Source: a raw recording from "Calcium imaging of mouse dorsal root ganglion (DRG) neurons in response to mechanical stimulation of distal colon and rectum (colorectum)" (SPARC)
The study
The authors image whole dorsal root ganglia (DRG), ex vivo and still connected to the mouse colorectum, while applying distension, mucosal shear or chemicals to the colorectum, to find which sensory neurons respond and where they lie.

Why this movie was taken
It is one of many routine recordings and was not chosen for what it shows. T13 DRG, mouse 20200624 (female, 18.2 weeks, saline group). Stimulus, read from the file name: fluid flow along the colorectal lining (mucosal shear; 20-30 ml/min in the record); onset times not recorded. VGLUT2 sensory neurons express the calcium indicator GCaMP6f; widefield. Top: fluorescence, reduced in size. Bottom: same field, aligned, each spot's rise over its baseline relative to its surroundings (black none, white 4%), lightly smoothed; it hides field-wide changes, and movement, focus shifts, debris or dust can light it up. 175 frames, about 0-35 s (timed from this mouse's other recordings), one in 12 kept, so brief events may be missed. Scale unknown. Only a small share of a ganglion's neurons serve the colon.

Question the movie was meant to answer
Do any neurons in this ganglion change their calcium signal during mucosal shear, and if so which, where and when?

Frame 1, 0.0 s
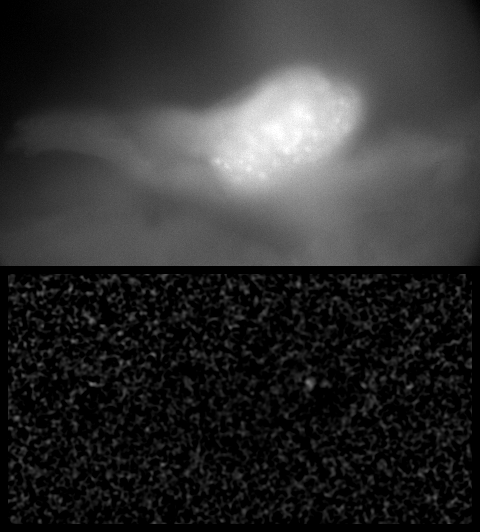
The T13 ganglion holds the cell bodies of spinal sensory neurons, each with one axon that splits into a branch to the periphery and a branch to the spinal cord. A minority of these neurons reach the colorectum through the splanchnic nerves, where endings in or near the mucosa can be deformed by fluid moving along the lining. Mechanically gated channels would then depolarise the ending, spikes would travel up the axon, and those invading the cell body would open voltage-gated calcium channels. GCaMP6f in the VGLUT2 neurons reports that calcium entry, rising within a fraction of a second and fading more slowly, so the test is whether shear drives any of these cell bodies.

At the start the ganglion is almost entirely quiet. Resting GCaMP fluorescence fills it and extends weakly into the nerve or root on either side, with single somata resolved mainly along its margin; deeper cells blur together. One soma-sized spot within the bright central part of the ganglion stands slightly above its baseline, by perhaps 1–2%, with a fainter neighbour. This may be a neuron with ongoing activity or calcium still clearing from earlier firing, but a small focus difference could look the same. With flow onset unrecorded, it cannot yet be attributed to shear.

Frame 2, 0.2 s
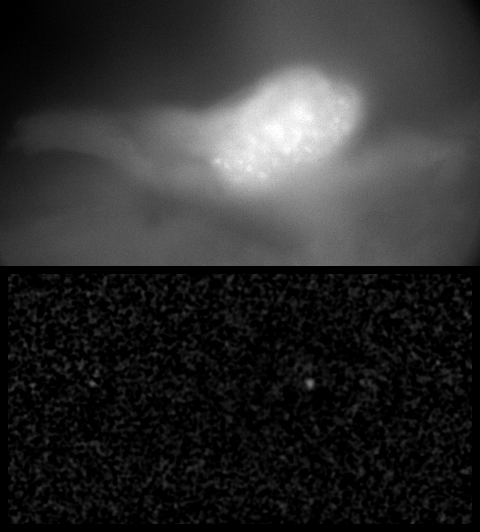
One soma in the bright central part of the ganglion still holds its slightly raised GCaMP signal, while the rest of the ganglion stays quiet. The signal is now a compact, cell-sized patch at roughly the same 1–2% above baseline. Its persistence makes random noise a less likely explanation. The faint neighbour has sunk into the background flicker, so the earlier hint of a second raised cell is not supported.

A steady level over 0.2 s fits calcium that is already elevated, either because the neuron keeps firing or because pumps and exchangers are still clearing an earlier load, and GCaMP6f would barely decay in that time. A small, lasting focus offset would also look steady, so activity is not proven. No other soma rises above the noise, so there is no sign yet of neurons being recruited by shear.

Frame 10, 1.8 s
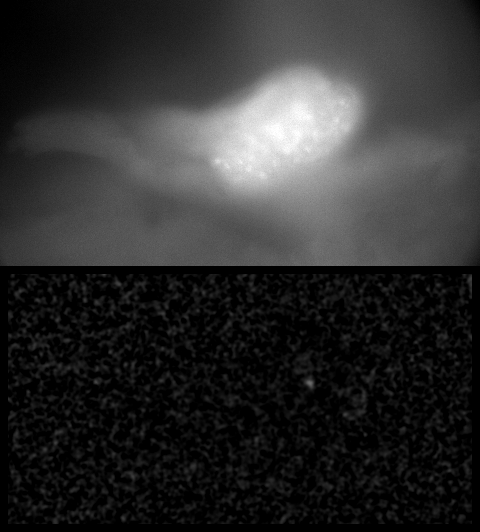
A second cell may have fired briefly while the first stays mildly raised. At the ganglion's margin, close to where it joins the nerve or root, a soma-sized spot appears between 0.4 and 0.8 s, holds at about 1% through 1.2 s, and has faded into the flicker by 1.8 s. Its fast rise and slower fall in one place suit a small calcium load, perhaps from one or a few spikes, followed by pumps and exchangers clearing it. It is so weak, and so near the edge, that slight tissue movement remains possible.

The central soma has dimmed only slightly over 1.6 s. A single brief burst would probably have faded more, so low-rate firing, slow clearance or a lasting focus offset fits better. A faint arc along the margin facing away from the possible second cell appears from 1.6 s; its outline suggests a small shift rather than firing cells. Two weak, unsynchronised signals do not show recruitment by shear.

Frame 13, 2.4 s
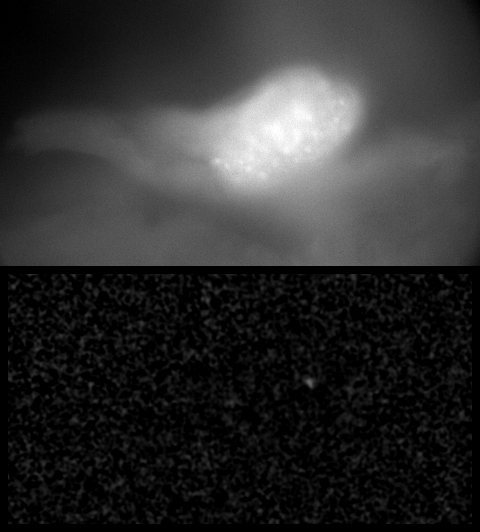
The ganglion remains quiet apart from the central soma, whose GCaMP signal stays near 1–1.5% above baseline with no clear fall between 1.8 and 2.4 s. In a similar ex vivo preparation, single spikes usually lift somatic GCaMP6f by more than 3% and the signal is back at baseline within 1–2 s [PMC6513768], so calcium left over from one brief burst is now less likely. Separate low-rate spikes should also show as ripples, and none stands out. Firing would therefore have to be merged into a plateau or diluted by out-of-focus light, while slow clearance by mitochondria or a lasting focus offset would look much the same.

The possible second cell at the margin is faintly back at 2.4 s, at about 0.7% and in the same place. That is too weak to call a second burst, but a return to one site is a little more than noise would give. The faint arc at the opposite margin breaks up by 2.4 s, consistent with slight tissue movement rather than a group of active neurons. Nothing here indicates that shear is recruiting neurons.

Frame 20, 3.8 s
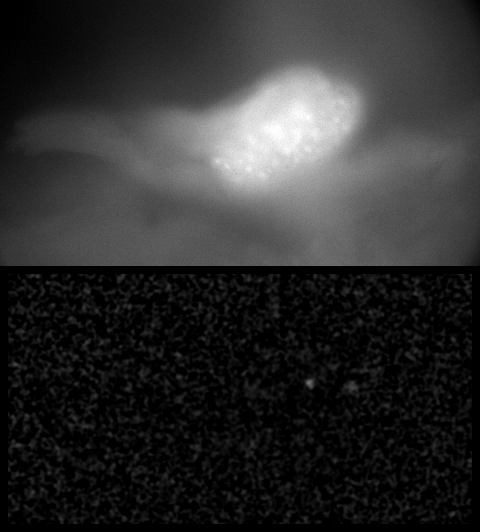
Another neuron may be starting to take up calcium near the ganglion's margin, to one side of the central soma. Its GCaMP signal is no more than a flicker-level trace until about 3.2 s, emerges at 3.4 s, and holds near 1% at 3.6 and 3.8 s. A rise spread over a few tenths of a second would suit several spikes whose calcium loads add up faster than pumps clear them. The patch is broader and softer than the central soma, so the cell probably lies deeper, or two neighbours contribute. A slight tissue shift at the nearby edge could produce the same signal, and only continued growth or a decay in place would favour firing.

A smaller spot closer to the ganglion's end rises slightly earlier, to about 0.75% from 3.0 s, and stays above the flicker. Two nearby sites brightening within half a second could be neighbouring neurons, or one shift along that edge. The central soma stays near 1.5% and does not step up with them, so no shared drive is evident, and the faint return of the possible second cell has gone by about 3 s. With flow onset unknown, these weak signals are still not a shear response.

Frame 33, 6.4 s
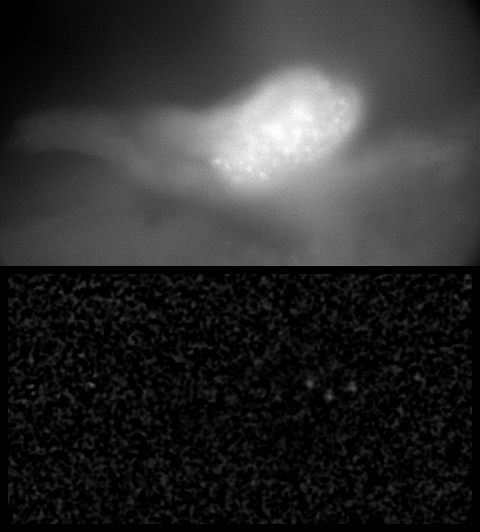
A third neuron has probably begun to load calcium, between the central soma and the marginal patch. Its GCaMP signal is barely above the flicker at 4.6 s, stays weak through 5.6 s, and stands out as a compact, soma-sized spot of just over 1% at 6.0 and 6.4 s. A climb over more than a second suits low-rate firing, with each spike adding calcium faster than pumps remove it; one burst would rise more sharply.

The marginal neuron weakens around 5.2 s and recovers by 6.0 s in the same place, which favours renewed spiking over a one-way tissue shift. The central soma has slipped to nearer 1%, so the three are not rising together. That argues against one shared drive, but neurons with different thresholds could be recruited in turn. Slow focus drift across neighbouring cells remains possible, and brief glints along the nerve at 5.2 and 6.4 s hint at movement. Shear is still unproven as the cause.

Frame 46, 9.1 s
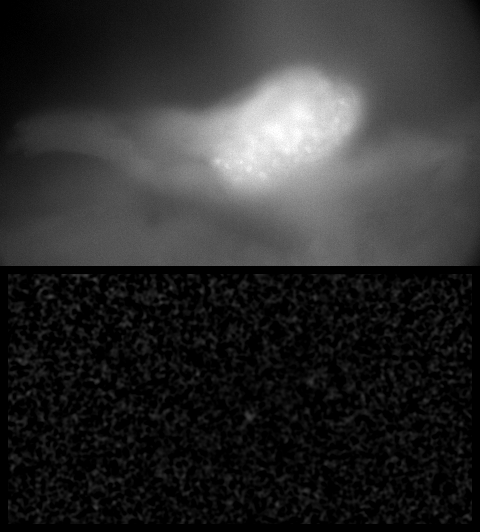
The three active-looking neurons are losing their calcium signal while a fourth soma gains one. The central soma holds near 1–1.5% through 7.6 s, then sinks close to the flicker by 9.1 s. The marginal neuron and its neighbour weaken from 6.8 s, briefly recover at 7.2 s and have nearly gone by 8.2 s. Decay over a second or so suits firing that stops while pumps and exchangers clear the cytosol. The central soma's fall also makes a permanent focus offset unlikely.

The fourth soma lies toward the other end of the ganglion, among the resolved cell bodies. Its faint trace at 6.8–7.6 s becomes a compact spot of about 1% from 8.2 s and persists to 9.1 s, as spikes adding calcium faster than it is removed would do.

However, neighbours fading together while a distant cell rises could also reflect a slight tilt or focus change. Shear-linked recruitment remains undemonstrated, since flow onset is unknown and signals are so small.

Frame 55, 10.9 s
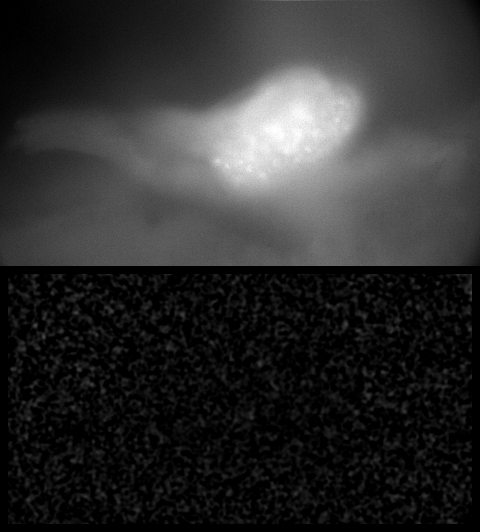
The fourth soma is probably firing less and clearing some of its calcium, but it has not returned to rest. Its GCaMP signal holds near 1% through about 10.1 s and eases to about 0.6% by 10.7–10.9 s, still as a compact spot in the same place. A plateau followed by a partial fall suits spiking that becomes sparser, so that pumps and exchangers gain on calcium entry. A single burst would usually have cleared within 1–2 s in this kind of preparation [PMC6513768].

The last traces of the central soma sink into the flicker by about 10.1 s. The third neuron, between it and the margin, is still faintly raised, at about 0.7% around 9.7 s, before it too fades. None of the first three cells recovers fully as the fourth declines, so a simple back-and-forth tilt, which should have restored them, becomes less likely. Slow focus drift is still possible at this signal size. If mucosal flow is running by now, it is not holding any visible neuron in strong firing; if it has not begun, this is the ganglion's resting state.

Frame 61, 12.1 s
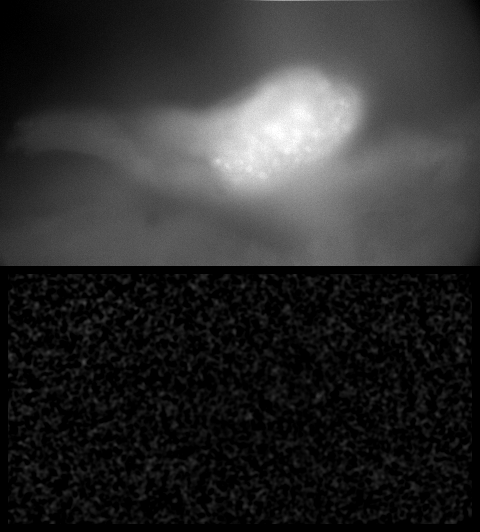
The ganglion is close to rest, with one neuron still slightly raised. The fourth soma keeps a faint, compact GCaMP signal of about 0.6–0.8% from 10.9 to 12.1 s, in the place where it stood earlier, so its calcium is draining slowly or a few spikes still refill it. In the last two frames a second compact spot, on the side of the first three candidates, lifts from baseline to about 0.7%. That could be the first calcium entry of a new run of spikes, but two frames at this level are not enough to tell.

The central soma, the marginal neuron and the third neuron do not recover. Strong bursts in superficial cells should have been caught, because GCaMP6f outlasts a spike by a second or more in such ganglia [PMC6513768]. Firing in deep cells, diluted by out-of-focus light, could still go unseen. The near-quiet is compatible with flow that has not begun, or with flow that does not drive these neurons hard enough to detect.

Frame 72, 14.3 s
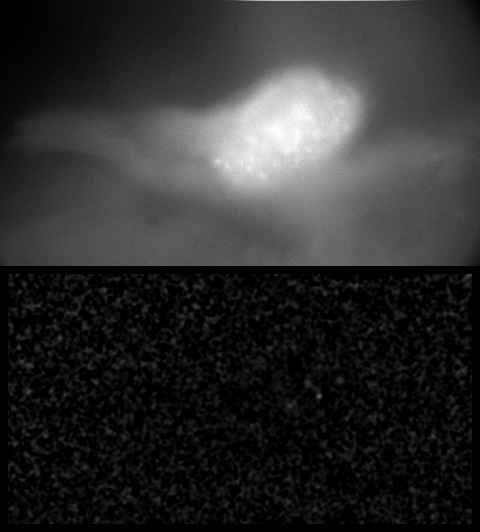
One soma on the side of the ganglion where individual cell bodies are resolved has probably begun firing. Its GCaMP signal climbs from baseline at 11.7 s to about 1.5% by 12.7 s and is still there, as a compact, cell-sized spot, at 14.3 s. A rise within about a second, followed by nearly 2 s with only a slight dip, suits repeated spikes whose calcium entry roughly matches removal; after one small burst, pumps and exchangers would probably have pulled it down. A lasting focus step remains possible, although the ganglion as a whole neither shifts nor loses sharpness abruptly as the cell brightens.

The fourth soma meanwhile fades completely by about 13.3 s. From then, a softer patch toward the ganglion's end rises to about 0.6–0.7% and stays, as a deeper neuron with a small, steady calcium load would. The central soma's site and another deeper patch are faintly raised at 14.3 s as well. With one cell falling while others rise there is no sign of a single drive, and these onsets cannot be tied to shear because the flow timing is unknown.

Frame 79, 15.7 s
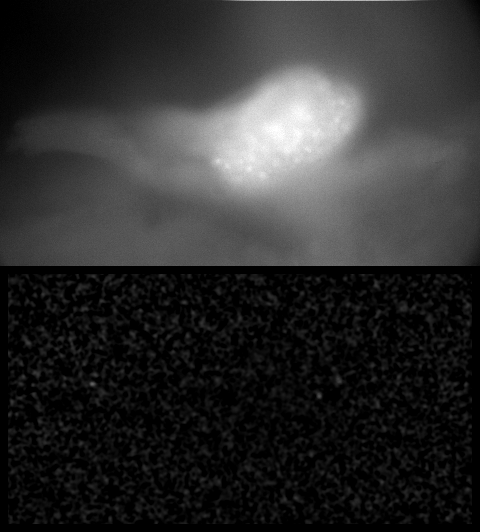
The soma that began firing about 3 s ago probably fires more for a moment and then slows. Its GCaMP signal stays compact and in place while swelling to about 2% at 14.9 s and sinking to about 1.2–1.3% by 15.7 s. A rise and fall within a second or so, on top of a raised level, suits an extra group of spikes whose calcium is then cleared by pumps and exchangers. A fixed focus offset should not wax and wane like this.

The softer patch toward the ganglion's end is probably a second active neuron. It has held near 0.7–0.9% since about 13.5 s and is strongest around 14.9–15.3 s. Its blurred outline suits a deeper cell or overlapping neighbours, though slight movement could add to it. The other patches seen at 14.3 s are lost soon after, so they do not support a growing group of neurons.

A speck along the nerve or root at 15.7 s lies where specks have flickered since the start, as debris would, and does not count as conducted activity. At most two cells are clearly involved, and shear is still unproven as their drive.

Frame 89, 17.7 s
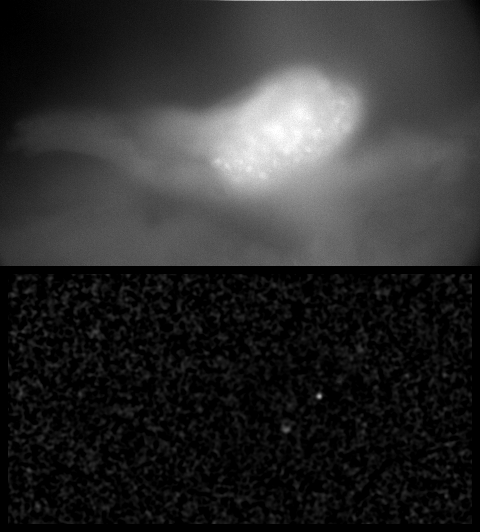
The soma raised since about 12.5 s is probably firing faster, and a second neuron fires its own distinct burst. The first cell's GCaMP signal climbs steadily from about 16 s and reaches nearly 3% at 17.7 s, the strongest signal so far. A climb in the same compact spot suits calcium entry overtaking removal, and weakens the idea of a fixed focus offset.

The newcomer lies about midway along the margin where cell bodies are resolved. It jumps from near baseline at 16.1 s to about 2% by 16.9 s, holds to 17.3 s and has fallen by roughly a quarter at 17.7 s. Of the signals so far this looks most like spikes: it rises sharply, starts to decay and stays in one place. Its fading outline forms a crescent around a darker centre, which could be cytosolic GCaMP outside the nucleus or a slight shift of a bright cell.

The softer patch toward the ganglion's end persists near 0.6%, weaker than before but not gone. The two stronger cells overlap without following the same course. A brief burst is how mucosal endings typically answer light stroking [PMC6288476], but with flow onset unknown, shear remains only a possible drive.

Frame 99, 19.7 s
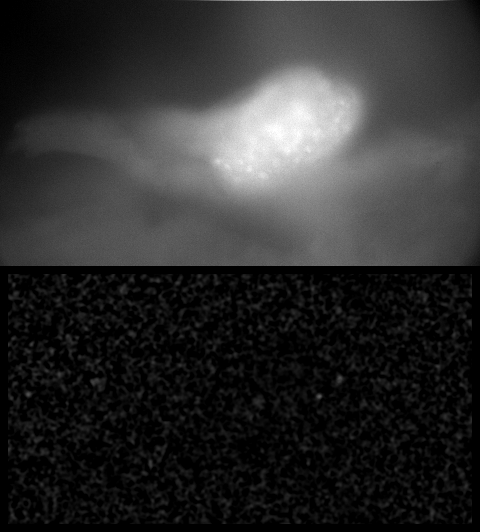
Both strong neurons are probably slowing their firing and clearing calcium. The compact soma's GCaMP signal stays above 2% through about 18.3 s, then falls to about 1.4% by 19.3–19.7 s, close to its level before the surge. A rise and fall confined to one compact soma is hard to explain by focus drift alone. Pumps and exchangers may be removing the added load while some spiking holds the rest.

The midway marginal cell declines more completely. Its signal falls from about 1.5% at 17.7 s to a faint trace near 0.6% at 18.7–19.1 s and is lost by 19.5 s. Clearance over about 2 s matches the 1–2 s return to baseline known for GCaMP6f in ganglion somata [PMC6513768] if a few last spikes delayed it.

The soft patch toward the ganglion's end never quite leaves and strengthens again, to just above 1% at 19.7 s. A deeper neuron with a small, fluctuating calcium load fits, although slight movement could add to it. The burst that ends and the signals that persist show neither a common drive nor a link to shear.

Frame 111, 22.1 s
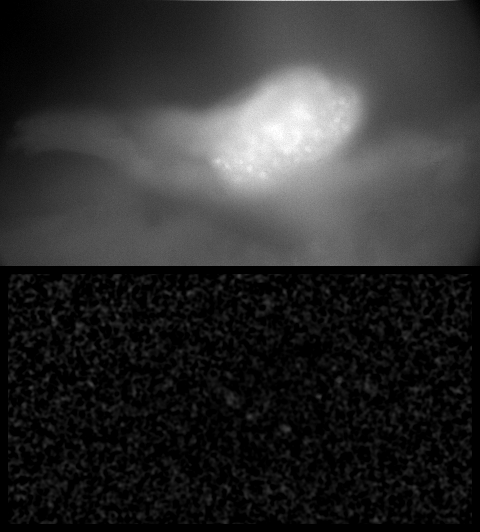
The strongest neuron is probably firing less again, while the fourth soma resumes. The compact soma's GCaMP signal recovers slightly, to about 1.7% at 20.1–20.5 s, then sinks to about 1% by 22.1 s in the same place. A decline this gradual suits spikes becoming sparser while pumps and exchangers remove calcium, though slow clearance remains possible.

Toward the end facing the nerve or root, the fourth soma, at rest since about 13 s, brightens again from about 20.3 s and reaches 1% by 21.1–21.3 s. Its return to the same site after several seconds favours a neuron with repeated runs of spikes over random noise. In the last two frames the midway marginal cell also starts to rise, to nearly 1%, and a soft patch next to the nerve or root appears beside it. A spot deeper in the ganglion, bright only from about 19.7 to 20.1 s, is too brief and faint to call.

The soft patch toward the ganglion's end stays near 0.7–1%, strongest at 20.3–20.5 s when a second small site beside it makes it look stretched along the margin. Several cells are now raised, but they started seconds apart, and shear remains unproven as the drive.

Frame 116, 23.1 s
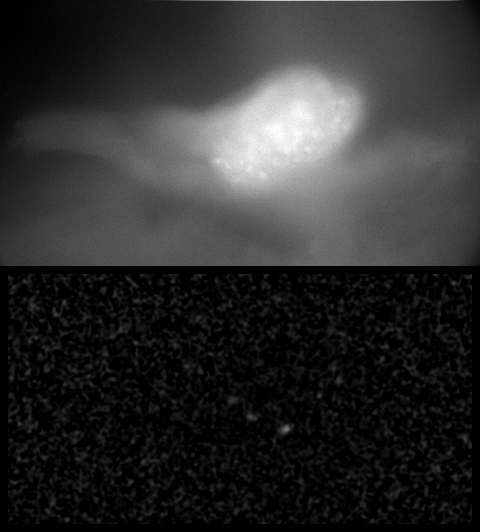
The midway marginal cell that burst at 16.7 s is probably firing again. Its GCaMP signal stays weak and elongated near 1% until 22.5 s, then tightens into a soma-sized spot and roughly doubles to about 2% by 23.1 s. A climb over some 0.4 s at the earlier site suits a short run of spikes whose calcium entry outpaces removal. A slight shift of a bright marginal cell could also sharpen the spot.

The patch next to the nerve or root, close to where a possible second cell lit in the first second, appears with it. It rises to about 1% at 22.3–22.5 s and is easing by 23.1 s. Because its centre wanders, an out-of-focus cell and a small tissue shift are equally plausible. Between the two, the fourth soma holds close to 1%, and the compact soma on the far side of the marginal cell also stays near 1%.

The marginal cell and the nerve-side patch begin within about half a second of each other, which is compatible with a shared input or a shared movement. Their peaks come apart, though, and the other two cells do not follow, so no common shear drive is evident.

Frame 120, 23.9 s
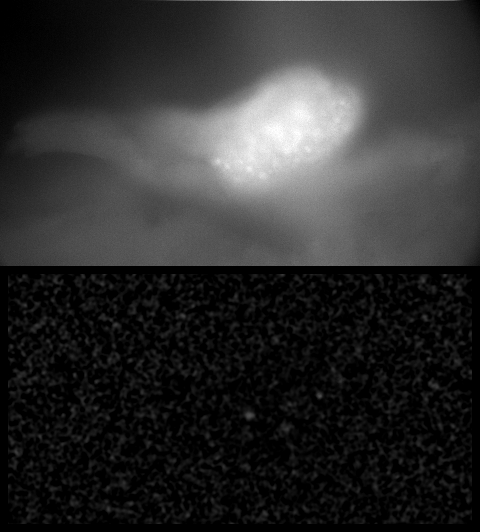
The neuron midway along the margin has probably ended its short run of spikes and is clearing its calcium. Its GCaMP signal, near 2% at 23.1 s, weakens in each successive frame and by 23.7–23.9 s is a soft trace close to the flicker. Losing more than half of the signal within about 0.8 s suits GCaMP6f after a small load, with pumps and exchangers removing the calcium.

The fourth soma, toward the nerve or root, stays in place at about 1.3%, so firing there probably continues. Because the two behave oppositely, a shift of the whole ganglion is a weaker explanation, though a slight tilt could still move them differently. The softer patch next to the nerve or root fades alongside the marginal cell and is lost by about 23.7 s, so these two have now risen and fallen within a second or so of each other. The compact soma on the other side dips slightly at 23.3 s and is back near 1% by 23.7 s. Activity this brief, in cells that only partly overlap in time, still gives no sign of a sustained shear drive.

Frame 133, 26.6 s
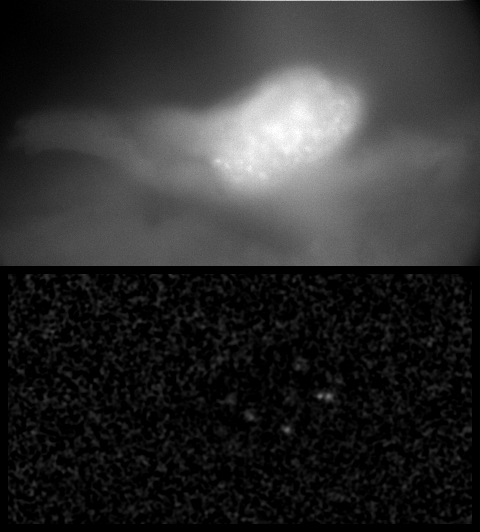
Three neurons on the side where cell bodies are resolved have probably raised their calcium within a second or so of each other, the closest this recording has come to joint activity. The compact soma steps from about 1.4% to 2% at 25.1–25.3 s and then holds between 1.7 and 2%. Its immediate neighbour, at the site of the third neuron seen near 6 s, emerges at 24.7 s and climbs to about 1.8% by 26.6 s. The midway marginal cell, quiet after its run at 23 s, returns at the same site from 25.1 s and reaches about 1.7% by 25.9 s. Renewed spikes whose calcium entry outpaces removal would fit, and the fourth soma, still near 1.3%, need not have changed its firing.

A shared input could recruit these cells together, but so could a slight tilt along one margin. The whole ganglion dims by about half a percent in a single frame at 26.4 s, which may be a brief movement or focus jolt; it comes after the rises and lasts too briefly to explain them. Specks along the nerve or root have flickered at the same places throughout and say nothing about conduction. Without flow timing, shear is a possible drive, not an established one.

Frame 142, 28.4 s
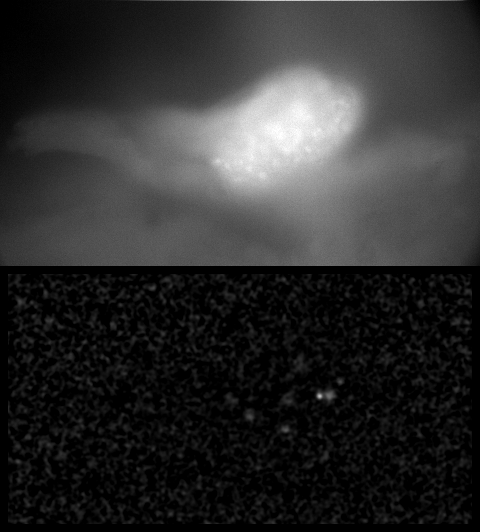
The raised group now includes more of the ganglion, and the compact soma pulls ahead of the rest. From about 27.2 s it climbs in place, from 1.6% to nearly 3% by 28.4 s, matching its earlier peak. A rise over about a second suits renewed spikes whose calcium entry outpaces removal. Its neighbour does not give way but stays near 2%, so the two are not trading signal, as a shift between touching cells would make them do. The midway marginal cell holds about 1.5–1.7% until 28.2 s and only then begins to fall.

The patch next to the nerve or root returns from about 26.6 s, peaks near 1.1% at about 27.5 s and weakens by 28.4 s. It thus overlaps the marginal cell for the second time, and a diffuse patch deep in the ganglion brightens over the same seconds. Several sites rising within about 3 s would fit a shared input with staggered recruitment. Movement is a real rival for the soft patches, because the whole ganglion dims by nearly 1% in a single frame at 27.0 s, as in a brief jolt. That jolt cannot account for the compact soma, which keeps climbing afterwards. Shear remains unproven.

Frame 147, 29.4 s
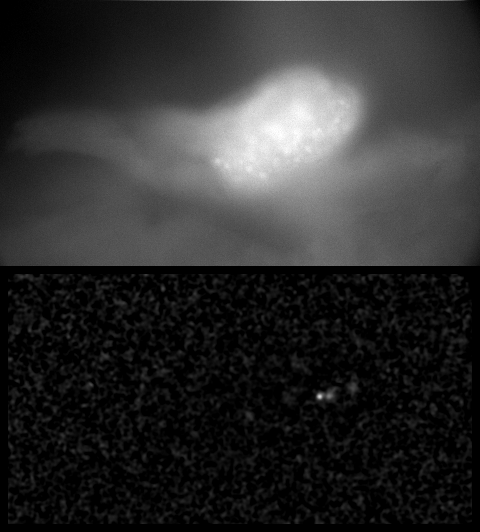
The adjoining pair now carries most of the ganglion's visible activity, while neurons toward the nerve or root return to rest. The stronger soma rises a little further, to about 3.3%, between 28.4 and 29.4 s. Continued spiking, with calcium entry at least balancing removal, fits better than one burst, which pumps and exchangers should have begun to clear. Its softer neighbour stays near 2%, though some of its signal may be light spread from the brighter cell.

The midway marginal cell falls to the flicker by about 29.0–29.4 s, and the fourth soma eases to about 0.7%, as expected if both are firing less. At the ganglion's end a broad patch emerges from 29.2 s and reaches 1% by 29.4 s. It sits exactly where the marginal neuron of the first 8 s had been raised, so this is probably the same deep cell becoming active again after some 20 s. So close to the edge, a slight tilt that also dims the other two remains a rival. Activity narrowing to one pair, with one earlier cell returning, shows no general recruitment by shear.

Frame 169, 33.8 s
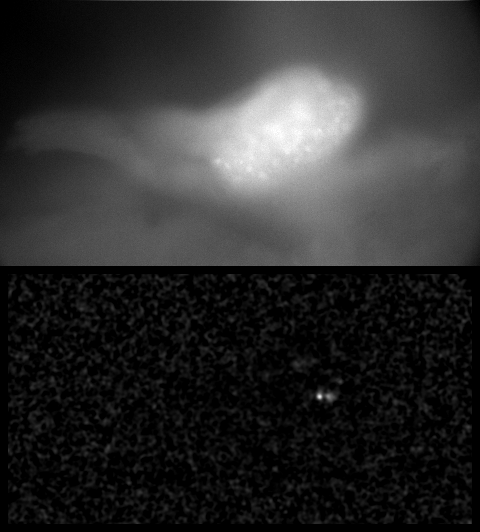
The adjoining pair is probably still firing, with the stronger soma now at the highest calcium level seen in this recording. Its GCaMP signal dips slightly near 30–31 s, then creeps up to about 3.6% by 33.8 s, while its softer neighbour remains near 2%. More than 5 s without decay fits repeated spikes whose calcium entry keeps pace with pumps and exchangers, and makes one burst unlikely. No separate transients ride on the plateau, however, so slow clearance or a lasting focus change across two touching cells could still hold both up.

The marginal neuron at the ganglion's end stays near 0.8–1%, rises to about 1.6% at 30.8–31.0 s and is lost by 31.6 s. A late surge and a fall within about 0.6 s in one place look more like spikes and clearance than drift. The fourth soma, nearly at rest by 32 s, briefly regains about 1% at 33.0 s. A diffuse patch deep in the ganglion and the soft one toward its end stay below or near 1%.

In the colon's splanchnic supply, mucosal endings are rare, usually silent at rest and answer stroking with a brief burst [PMC6288476]. A plateau this long therefore does not resemble their usual shear response, though prolonged flow or another type of ending could give one.

